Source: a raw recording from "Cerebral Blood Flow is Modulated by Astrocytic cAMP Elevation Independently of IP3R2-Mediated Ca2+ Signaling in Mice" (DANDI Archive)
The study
Astrocytes wrap the brain's blood vessels. The authors ask whether raising astrocyte cAMP changes vessel diameter, and whether this needs calcium release through IP3 receptor type 2 (IP3R2). Mouse cortical astrocytes express bPAC, a bacterial enzyme that makes cAMP under blue light.

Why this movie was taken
It is one of many recordings, not chosen for what it shows, comparing IP3R2 wild-type and knockout mice after the light pulse; startle sessions are another comparison. Here: a wild-type male with bPAC, 20 weeks, awake; somatosensory cortex from above, one-photon macroscope. Left: fluorescence of a red astrocytic calcium indicator, brighter as calcium rises; vessels are dark and single cells are not resolved. Right: smoothed change from the first 14 s (mid-grey none, white +20%, black -20%). Blue light is on from 14.2 to 15.2 s; the even flash then is light leaking into the camera. The clip runs 0 to 89.4 s, 0.6 s per frame (three raw frames averaged), cut from a longer recording. Motion and bleaching are not corrected; blood volume, movement and bleaching also change brightness. Scale not recorded; the picture may be rotated or mirrored.

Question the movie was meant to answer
Does the astrocyte calcium signal, or the appearance of the vessels, change after the light pulse in a wild-type mouse, and if so when and where?

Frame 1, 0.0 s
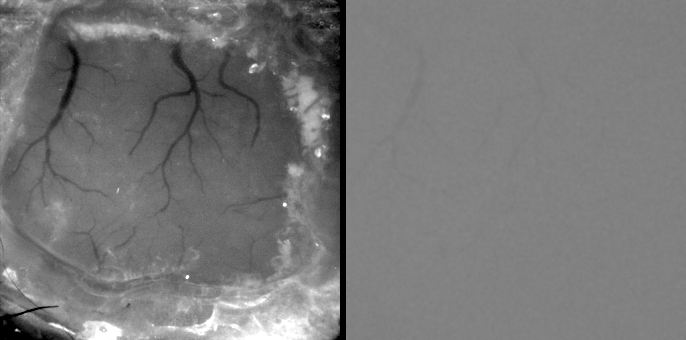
Astrocytes tile this patch of awake somatosensory cortex, and their endfeet sheathe the vessels that supply it, so they sit between neurons and blood flow. Their indicator gives the diffuse glow across the window, pooled from many unresolved cells. The pial vessels stand out as dark, tapering trees because haemoglobin absorbs light and the blood carries no indicator; arteries and veins cannot be told apart with confidence here.

In astrocytes generally, Gq-coupled receptors, for instance those for noradrenaline, generate IP3, which opens IP3R2 on the endoplasmic reticulum and releases calcium. Calcium and cAMP can both alter what endfeet release onto vascular smooth muscle, which sets vessel calibre. The blue pulse will make bPAC produce cAMP inside astrocytes, bypassing receptors. This wild-type mouse still has IP3R2, so cAMP could in principle recruit calcium from those stores, act on vessels by another route, or both.

For now the astrocytes are at rest: the change map is almost uniformly neutral, with no patch of raised calcium. The larger vessels appear only slightly darker than their pre-light average, which may reflect marginally more blood or wider calibre, as vessel tone fluctuates in awake animals, though a small brain shift could also contribute.

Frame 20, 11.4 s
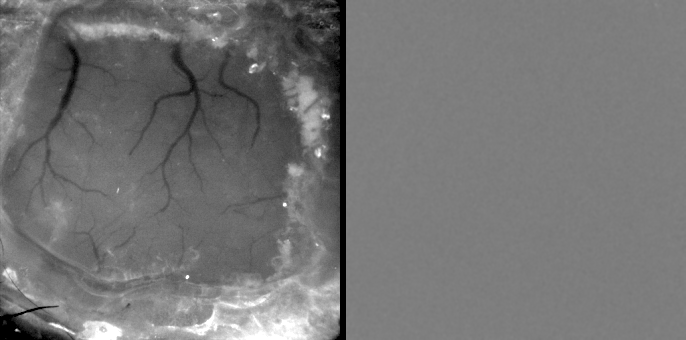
The astrocytes stay close to rest up to the eve of the light pulse, but the baseline is not perfectly quiet. The cortex brightens evenly by a little over 1% at 4.8 s and by less than 1% at 7.2 s, each time for about a second. Tissue outside the window brightens too, by roughly half to four fifths as much, so a slight change in illumination, focus or tissue blood explains these bumps at least as well as a shared calcium event. No wave, patch or larger surge appears, such as the noradrenaline-driven ones known from startled mice. Small events in single processes or endfeet would be lost in the pooled glow.

The pial vessels fluctuate with the tissue. Their faint darkening at the start is gone by 1.8 s. At 4.2 to 4.8 s they reverse: the two larger trees and several branches turn clearly lighter than nearby cortex, then return to neutral by 5.4 s. The picture does not shift sideways, and vessel width does not measurably change, so slightly less blood or a momentary change of focus is likelier than movement across the view. Vessel contrast therefore reverses within seconds without any blue light, and a response after the pulse must be larger or more lasting than this.

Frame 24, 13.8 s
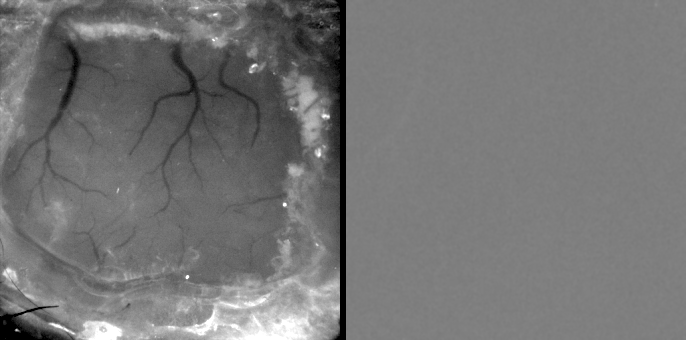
The astrocytes and vessels do not visibly change in the last seconds before the pulse, so the cortex enters stimulation with calcium at its resting level. The change map stays neutral across the window, and its slight overall shifts are no larger than frame-to-frame flicker. At 13.8 s the large vessel on one side of the window seems a trace lighter along its course. That is too faint and brief to count as an event, and a tiny brain shift or slightly less absorbing blood would explain it as well as endfoot calcium would.

bPAC has not yet been driven by the blue light, so none of this can be a response to light-evoked cAMP. It gives a practical yardstick: a later response should exceed this flicker and outlast the light-leak flash, and a vascular one should also follow the vessels.

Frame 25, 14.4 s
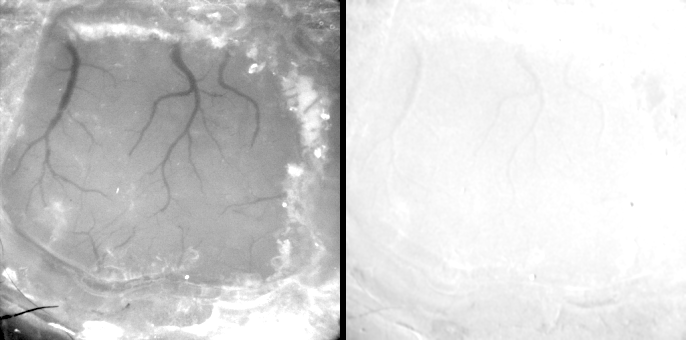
The blue light is now on, so bPAC in the astrocytes should be starting to convert ATP to cAMP, but the cells' calcium cannot be read in this frame. The whole field, including tissue outside the cortical window, brightens at once and drives most of the change map to its ceiling. That is the light leak, not a calcium wave.

The pial vessels keep their course and apparent calibre. They rise slightly less than the surrounding cortex, so their trees show faintly in the change map; haemoglobin absorbs blue strongly and probably soaks up some of the added light. This is not evidence of dilation, which would be surprisingly fast only about 0.2 s into the pulse.

In other work bPAC stays active for seconds to tens of seconds after light, so cAMP could keep accumulating once the flash ends. Any calcium or vascular response must be judged from then on.

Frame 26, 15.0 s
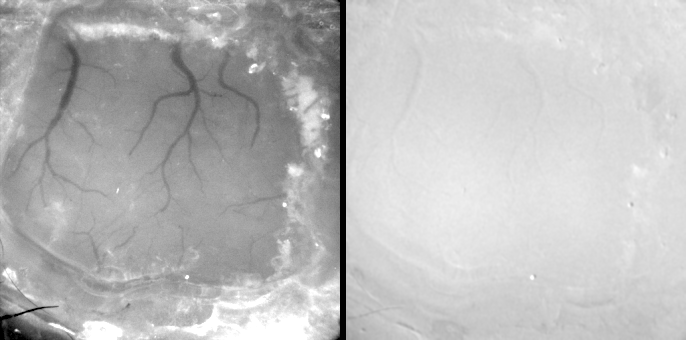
The astrocytes inside the window may be starting to brighten beyond the light leak, though this frame cannot yet show that calcium is rising. The overall glow has fallen, as expected if the averaged frame spans the end of the pulse, but it has not simply scaled down. At 14.4 s the surrounding tissue rose at least as much as the cortex; now the middle and lower cortex stands out as a broad, soft-edged area, while the tissue outside has faded more.

If this persists after the light is off, it could be an early calcium rise in many astrocytes, perhaps driven by cAMP. Blue light can also briefly brighten some red indicators without calcium, and a beam centred here would give a similar pattern.

The pial vessels keep their calibre. Their faint trace in the map is weakening with the leak, which supports absorption of the added light over dilation.

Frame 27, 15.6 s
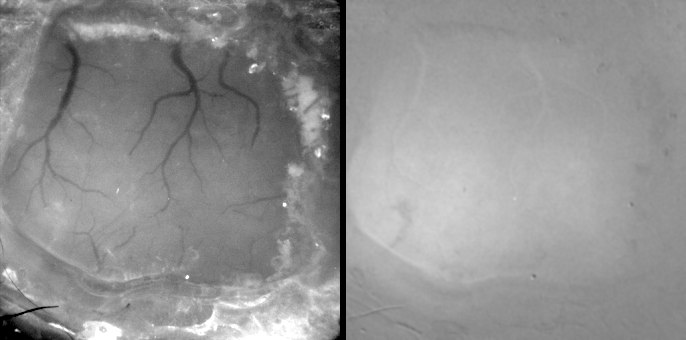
With the blue light off, the astrocytes across much of the middle and lower cortex now probably hold raised calcium. The tissue outside the window has fallen most of the way back, to about 2 to 3% above baseline, while this broad area stays about 9% above, and 10% towards one lower side, so leak alone no longer explains it. bPAC-made cAMP could be prompting calcium release through IP3R2, or calcium entry. Light-induced brightening of the red indicator, shaped by the beam, remains possible; in one red indicator, R-GECO1, it decays with a half-life below 1 s [PMC3586699], so it would be expected to fade soon, whereas a calcium response could keep growing.

The pial trees have switched from slightly darker to slightly lighter than nearby cortex in the change map, yet show no clear change in calibre. Endfoot calcium or a little less blood could do this, but so could glow scattered from surrounding astrocytes, which adds proportionally more over dark vessels. Since the flash the whole view, skull included, also sits a small fraction of a pixel to one side, which can leave fine light and dark edges. One curved lower patch over already bright tissue lags. Its absolute rise is about 13% smaller than its surroundings', so dilution by resting glow is only part of the reason; fewer responding astrocytes or less indicator may add to it. Constriction is not established.

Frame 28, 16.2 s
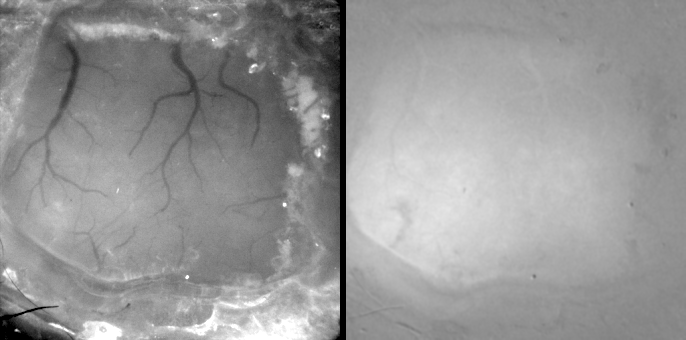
Astrocytes across the middle and lower cortex are now probably raising their calcium. The broad area brightens further a full second after the blue light ended, and the rise spreads toward the upper cortex, while tissue outside the window changes little. Neither leak nor a fading light-induced brightening of the indicator predicts this growth. Many cells seem to climb together, without a travelling front, as expected if bPAC made cAMP across the lit region. IP3R2 release is a plausible source but is not tested here; noradrenaline released because the awake mouse noticed the flash could also contribute.

The pial vessels keep their course and apparent calibre. Their lighter trace is fading, and one fine branch now looks slightly darker than its surroundings. My scattered-glow explanation at 15.6 s is therefore weakened, since that trace should have strengthened as the astrocytes brightened. A small shift or blood change may have contributed; dilation or constriction is still not shown.

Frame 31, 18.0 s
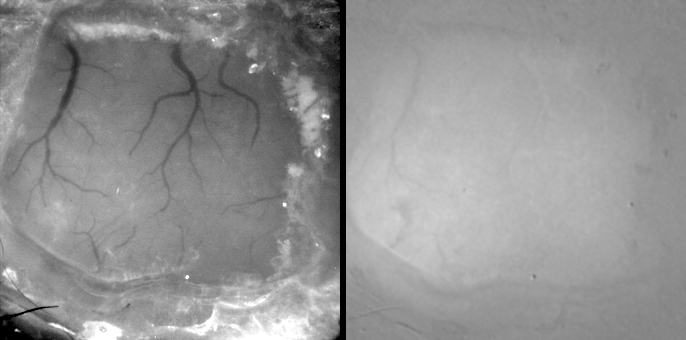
The astrocytes' broad calcium rise appears to crest at about 16.8 s and then partly subside. By 18.0 s the cortex is still above its pre-light level but dimmer than at 16.2 s. The lower cortex falls most, so the response becomes more even across the window. Many cells may be clearing calcium by pumping it back into stores or out of the cell while bPAC-made cAMP probably lingers. More blood in the tissue could also dim the glow by absorbing it, and a fading light-induced brightening of the indicator could contribute to the early drop.

The pial tree nearest the brighter side of the cortex now shows as a continuous darker line in the change map, meaning it brightens less than its neighbours. The central tree's lighter trace, still present at 17.4 s, is nearly gone by 18.0 s. Early filling or slight dilation would fit, but calibre shows no clear change and a small brain shift is possible, so the darkening must persist and grow to count as a vascular response.

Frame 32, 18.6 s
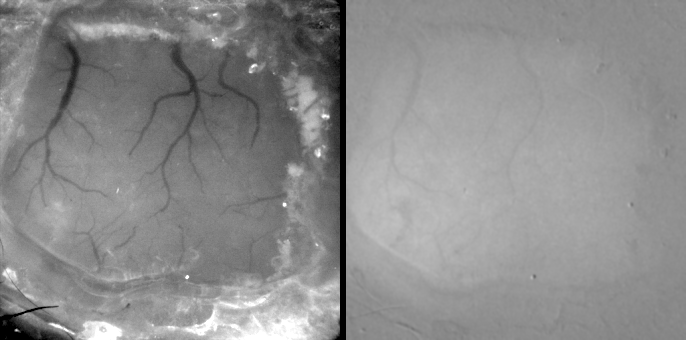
The pial vessels may be beginning to hold more blood, about 4 s after the light came on, but the sign is weak. The darker trace I asked to persist has done so along the tree on the brighter side. It has also spread to the central tree, which was faintly lighter until 17.4 s, and into several fine branches. These lines follow branches running in different directions without clear paired light and dark edges, so a simple sideways brain shift fits less well. Yet the darkening is only about as strong as the one at the very start of the clip, before any light, and the width of the largest trunk stays within about 2% of baseline. A small focus change could darken many vessels together, and the third main vessel stays faintly lighter, so dilation is not established.

The astrocytes' signal falls further but stays about 7% above baseline in the middle and lower cortex. Calcium is probably being cleared, although extra blood absorbing the glow would make that fall look steeper. If dilation follows, it would trail the calcium crest by a second or two, but this order alone cannot show whether calcium, cAMP itself or arousal drives it.

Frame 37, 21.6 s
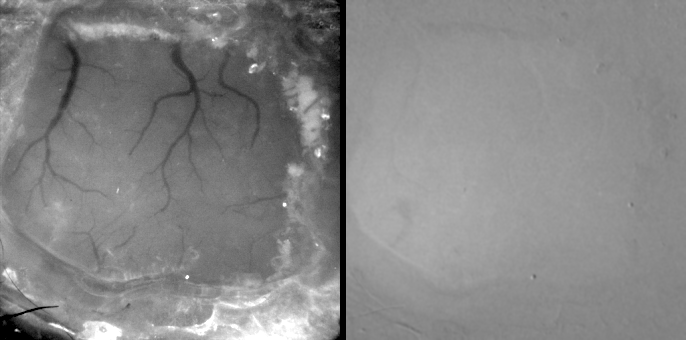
The astrocytes' calcium stays modestly above its pre-light level, about 6 s after the pulse ended, but no longer falls steadily. The middle and lower cortex drops to about 5.5% by 19.2 s, rebounds to about 7% at 20.4 s, then dims to about 5% by 21.6 s. This rebound is several times the frame-to-frame flicker, and it exceeds the small parallel rise outside the window. Lingering cAMP could be prompting a further brief calcium release or entry while pumps clear it, though a slow blood-volume change could shape it too.

The pial vessels do not sustain the darkening of 18.6 s. It weakens by 19.8 s, when the larger trees are close to neutral, and the central and third trees are faintly lighter at 20.4 s as the tissue brightens. No change in calibre is visible. A brief blood fluctuation or focus change fits at least as well as the start of dilation.

One small curved patch in the lower cortex keeps brightening less than its surroundings. It overlies already bright tissue, where strong resting glow dilutes the fractional rise, but its absolute rise is also about 13% smaller. Fewer responding astrocytes, less indicator or a steady bright background could therefore contribute.

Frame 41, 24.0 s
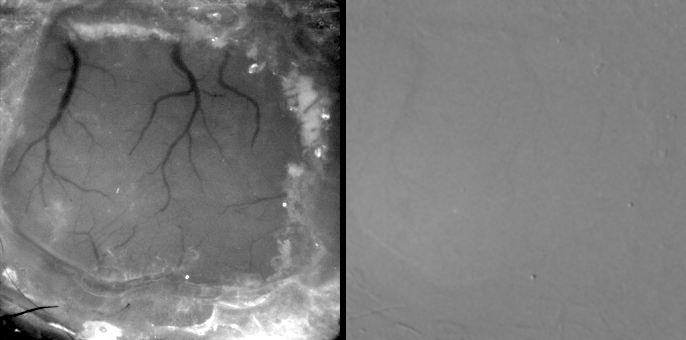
The astrocytes' calcium is probably returning close to rest, about 9 s after the pulse ended. The cortex brightens slightly and fairly evenly at 22.2 s, with a weaker rise outside the window, holds through 22.8 s, then drops quickly until only 1 to 2.5% remains, most on the lower side. The plateau I proposed at 21.6 s was therefore short-lived. The cells may be clearing calcium faster than any lingering cAMP can replenish it. One tiny spot in the lower cortex does the opposite: it becomes locally brighter by 22.8 s and outlasts the general fall, perhaps calcium rising in a single astrocyte or small cluster, though its identity cannot be resolved.

The pial vessels darken again as this happens. The trees near the brighter side and in the centre become continuous darker lines at 23.4 to 24.0 s, and the third vessel follows faintly, having been slightly lighter at 22.2 s. More blood would darken the vessels and dim the tissue together, so it may account for part of the fall; a focus change is also possible. No widening is clear.

The curved patch nearly vanishes as its surroundings dim, as expected of tissue that shares the response more weakly.

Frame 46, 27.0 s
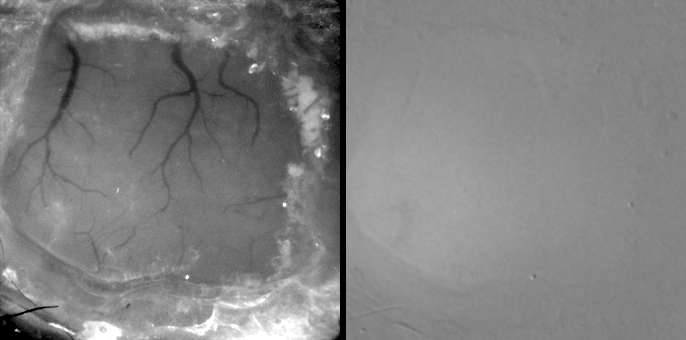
The astrocytes are probably starting another calcium rise, about 11 to 12 s after the blue light ended. The cortex sits close to its pre-light level at 24.6 to 25.2 s, edges up by 26.4 s, and brightens clearly at 27.0 s across the lower cortex, strongest toward the already bright side. Tissue outside the window rises by well under 1% at that moment, so most of the 2 to 3% gain since 25.2 s belongs to the cortex. Neither leak nor fading light-induced indicator brightening should return in the dark, so both are unlikely here. Lingering cAMP could be prompting renewed release through IP3R2 or calcium entry, but a spontaneous or arousal-driven noradrenaline surge in this awake mouse would look similar.

The tiny bright spot in the lower cortex persists through 25.2 s while the surrounding tissue is dim, then weakens from 25.8 s, so it behaves as a separate local event.

The pial vessels lose most of their dark trace by 25.2 s, while the tissue stays dim, so extra blood was probably not the main reason for the earlier fall. At 27.0 s the central tree looks faintly lighter, with no clear calibre change. The curved patch reappears as its surroundings brighten, again showing a weaker share of the response.

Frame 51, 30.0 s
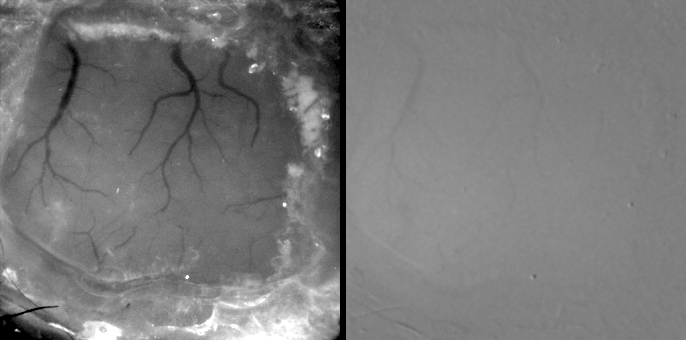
The astrocytes' second calcium rise is short: it crests around 27.0 to 27.6 s, then probably subsides as cells pump calcium away. The glow falls gradually from 28.2 s, leaving only a faint excess in the lower cortex by 30.0 s. A brief transient nearly 13 s after the pulse began fits a spontaneous or arousal-linked event at least as well as steady drive from lingering cAMP.

The pial vessels darken as the astrocytes dim. The tree nearest the brighter side strengthens step by step from 27.6 s down into its fine branches, and the central tree, faintly lighter before, joins by 30.0 s. Calibre does not clearly change. Similar darkenings at about 18.6 and 24.0 s also followed bright phases, roughly 6 s apart. Blood volume may therefore be oscillating slowly, as in vasomotion, either trailing astrocyte activity or itself shading the glow; rhythmic brain movement remains possible. This recurrence weakens the case for a single light-evoked dilation.

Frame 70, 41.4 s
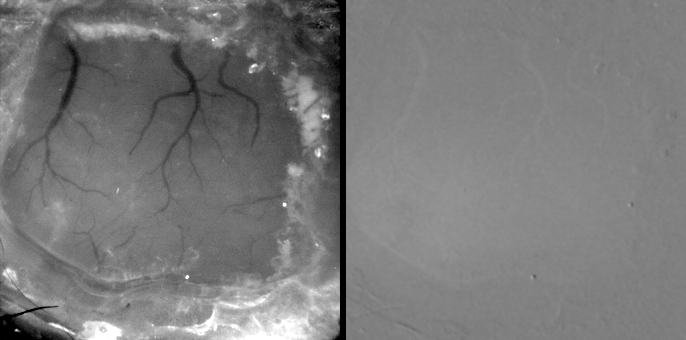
The astrocytes show no sustained or growing calcium response; their signal drifts up and down slightly, about 15 to 26 s after the pulse ended. After a small lift at 31.8 to 32.4 s, the middle and lower cortex brightens again to about 3% at 34.8 to 35.4 s, strongest toward the already bright side, and is already fading at 36.0 s. It falls to below 1% by 39.0 s and lifts slightly at 41.4 s. These swings are much weaker than the first crest. The 34.8 s rise is nearly as large as the one at 27 s and follows it by about 7 s, so slow rhythmic astrocyte activity or blood volume is as plausible as lingering cAMP.

The pial vessels change contrast in step with these swings. Their dark trace is mostly lost by 31.8 s, the central trees turn lighter as the tissue brightens at 34.2 to 35.4 s, and the tree nearest the brighter side darkens at 36.0 s as the tissue dims. The pattern repeats: from 18 s on, that tree is darkest about 1.2 s after the cortex is brightest. Blood filling that trails astrocyte activity would do this, but so could glow scattered over the vessels as the tissue brightens and lost as it dims. By 41.4 s all three main trees and some finer branches are lighter, with no visible narrowing.

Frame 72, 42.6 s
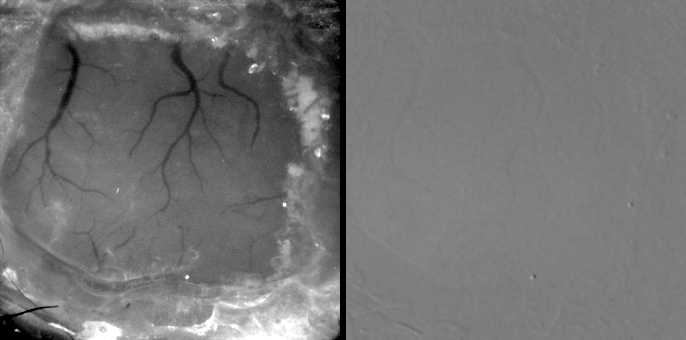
The astrocytes' faint calcium excess is probably gone by 42.6 s, about 27 s after the pulse ended. The lower cortex dims through 42.0 s until the window is almost evenly close to its pre-light level. This is another small drift, with no sign of a delayed cAMP-driven rise.

The pial vessels reverse contrast again within about 1.2 s. The light trace fades at 42.0 s, when a lower branch near the brighter side already looks slightly dark, and by 42.6 s that tree and the central one are thin darker lines, with the third following faintly. As at 36 s, they darken while the tissue dims. Slightly more blood could do both, and so could the loss of glow scattered over the vessels. The view does not shift sideways during the reversal, so lateral brain movement is unlikely, though a small focus change is not excluded. All three trees switch almost together with no visible widening, so neither dilation now nor constriction at 41.4 s is established.

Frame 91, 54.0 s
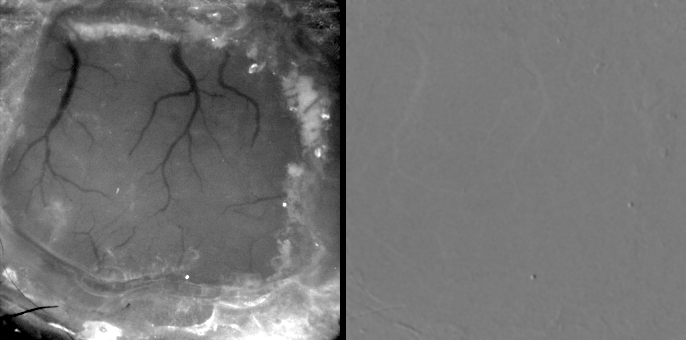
The astrocytes probably make one more small, brief calcium rise before settling just below their pre-light signal, nearly 39 s after the pulse ended. The lower cortex brightens to about 2% at 44.4 s, mainly toward the already bright side, while tissue outside stays flat, and the excess is gone by 45.6 to 46.2 s. A fainter lift follows at 49.2 s. Spontaneous or arousal-linked release fits these at least as well as residual cAMP. Between 51.0 and 51.6 s the cortex then drops by about 1% in one step, with a smaller drop outside. That is too abrupt for bleaching, so a change in illumination or focus, or more blood in the tissue, is likelier than calcium falling below rest.

The pial vessels keep reversing. They are lighter at 44.4 s, darker at 45.6 s, lighter again from 46.2 s, slightly darker at 51.6 s as the tissue dims, and lighter from 52.8 s, when some finer branches join by 54.0 s. On balance they now spend more time lighter than before the pulse, but the change is only a few tenths of a percent and calibre does not visibly narrow. Slightly less blood or a small focus drift could do this; constriction is not established.

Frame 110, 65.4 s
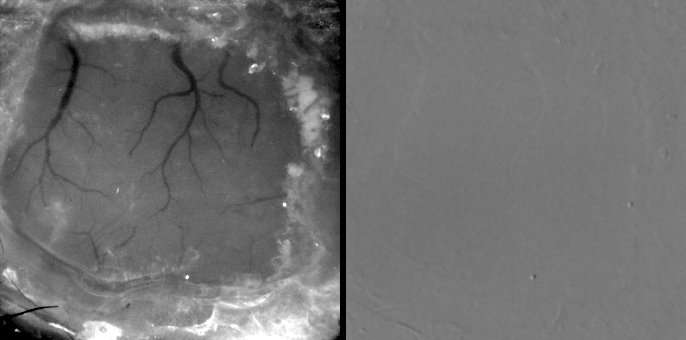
The astrocytes show no clear calcium rise by 65.4 s, about 50 s after the pulse ended, only a slow wavering below their pre-light level. The middle and lower cortex dims to about 2% below baseline at 58.8 s, recovers to within about half a percent by 62.4 s, when the upper cortex just reaches its pre-light level, and dims again by 63.6 s. Tissue outside the window moves the same way but less. Because the dimming reverses, bleaching cannot be its main cause; blood volume, illumination or a small change in calcium could each contribute.

The pial vessels continue to fluctuate around a slightly lighter state. Their trace strengthens at 60.0 s and is clearest in the central tree and its side branches at 61.8 to 62.4 s, as the tissue brightens. It nearly vanishes at 63.0 s and returns at 64.2 to 64.8 s. Slightly less blood followed by refilling would brighten and then dim vessels and tissue together, perhaps as vasomotion, without visible narrowing. The fine paired light and dark edges on the central trunk at 63.6 s come from the small sideways offset present since the flash, which has not grown, so they do not mark a new brain shift. Neither late constriction nor dilation is established.

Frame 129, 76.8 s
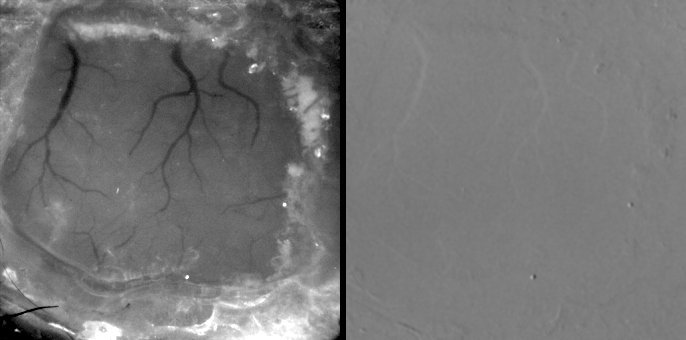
The astrocytes still show no late calcium response by 76.8 s, about 62 s after the pulse ended. The cortex stays 1 to 2% below its pre-light level through 75.0 s, least so in its upper part, then lifts to within about 0.6% at 76.8 s, with the upper cortex almost neutral. Tissue outside the window lifts too, so a small illumination change or a drop in tissue blood is likelier than a coordinated calcium rise. As at 62.4 s, the recovery shows that bleaching does not dominate this slow dimming.

The pial vessels keep fluctuating around a slightly lighter state. The tree nearest the brighter side lightens at 67.2 s, loses its trace at 70.8 s, and is clearest at 72.0 s, when the central and third trees are lighter too. The trace weakens by 75.6 s and recovers in all three trees and some side branches at 76.8 s. Slightly less blood, perhaps through slow vasomotion, could do this, but calibre does not visibly narrow and focus drift would look similar. The irregular waxing and waning argues against one sustained, light-evoked constriction.

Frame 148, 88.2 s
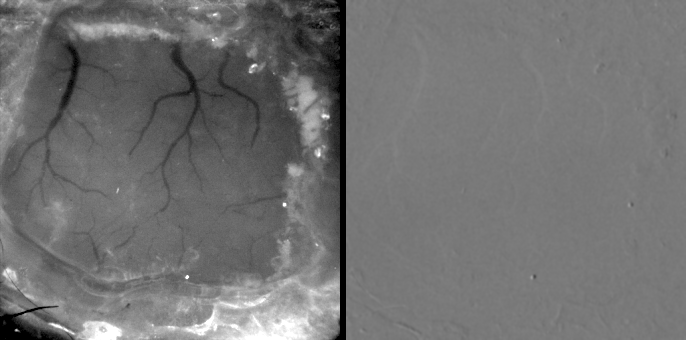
The upper cortex brightens on its own at 78.6 to 82 s, about 64 s after the pulse ended. It climbs from about 0.5% below its pre-light level at 77.4 s to 1% above at 79.8 s, dips at 81.0 s, peaks again at 81.6 s and is gone by 82.8 s, while the middle and lower cortex stay at or below baseline. At 81.6 s the brightening ends sharply at the window edge, so it belongs largely to the cortex, though tissue just above the window also rose at 79.8 s. A local, spontaneous calcium rise in the astrocytes there is possible. It is far smaller than the early response, favours a different region and comes too late to credit to the pulse. The whole window then dims to about 1 to 1.5% below baseline around 84.6 s, together with the tissue outside.

The pial vessels reach their lightest state of the clip since the pulse at the same time, 79.2 to 79.8 s, into the side branches of the central tree. They turn faintly dark at 82.8 to 84.0 s and regain a weak light trace by 87.0 to 88.2 s. Less blood in the upper cortex followed by refilling would explain vessels and tissue together, so blood volume competes with calcium here. The view moves sideways by only a few hundredths of a pixel, too little to explain the brightening. Calibre does not visibly change, so dilation or constriction is not established.

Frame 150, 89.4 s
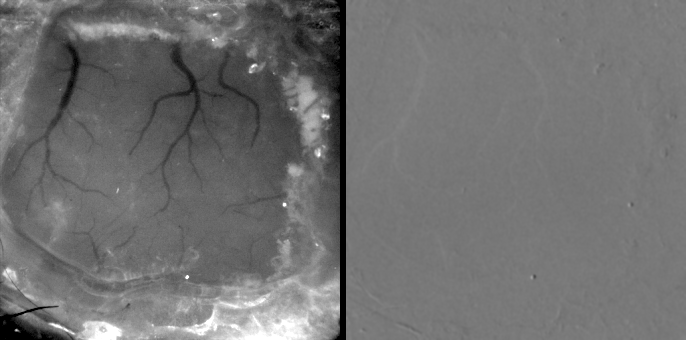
The astrocytes end the clip at rest, about 74 s after the pulse: the cortex stays about 1 to 1.5% below its pre-light level, much like the tissue outside, and the slight dimming at 88.8 s is within flicker. Whatever cAMP bPAC made, it leaves no visible lasting calcium elevation here, though bleaching or drift could hide a small one.

The pial vessels remain faintly lighter than before the light. Their trace weakens at 88.8 s, when one branch of the central tree shows a dark edge, then returns by 89.4 s along the central tree and the tree nearest the brighter side, into their branches. A reversal within 0.6 s is fast for a change in smooth-muscle tone. The view does not shift sideways, so a small focus or blood change, or the slight dimming and recovery of the surrounding glow, is likelier, and calibre does not visibly change.

Over the whole clip, the astrocytes' best light-timed response is the broad rise cresting near 16.8 s. Later swings are smaller and not clearly tied to the pulse, and one wild-type recording cannot show whether IP3R2 was needed.

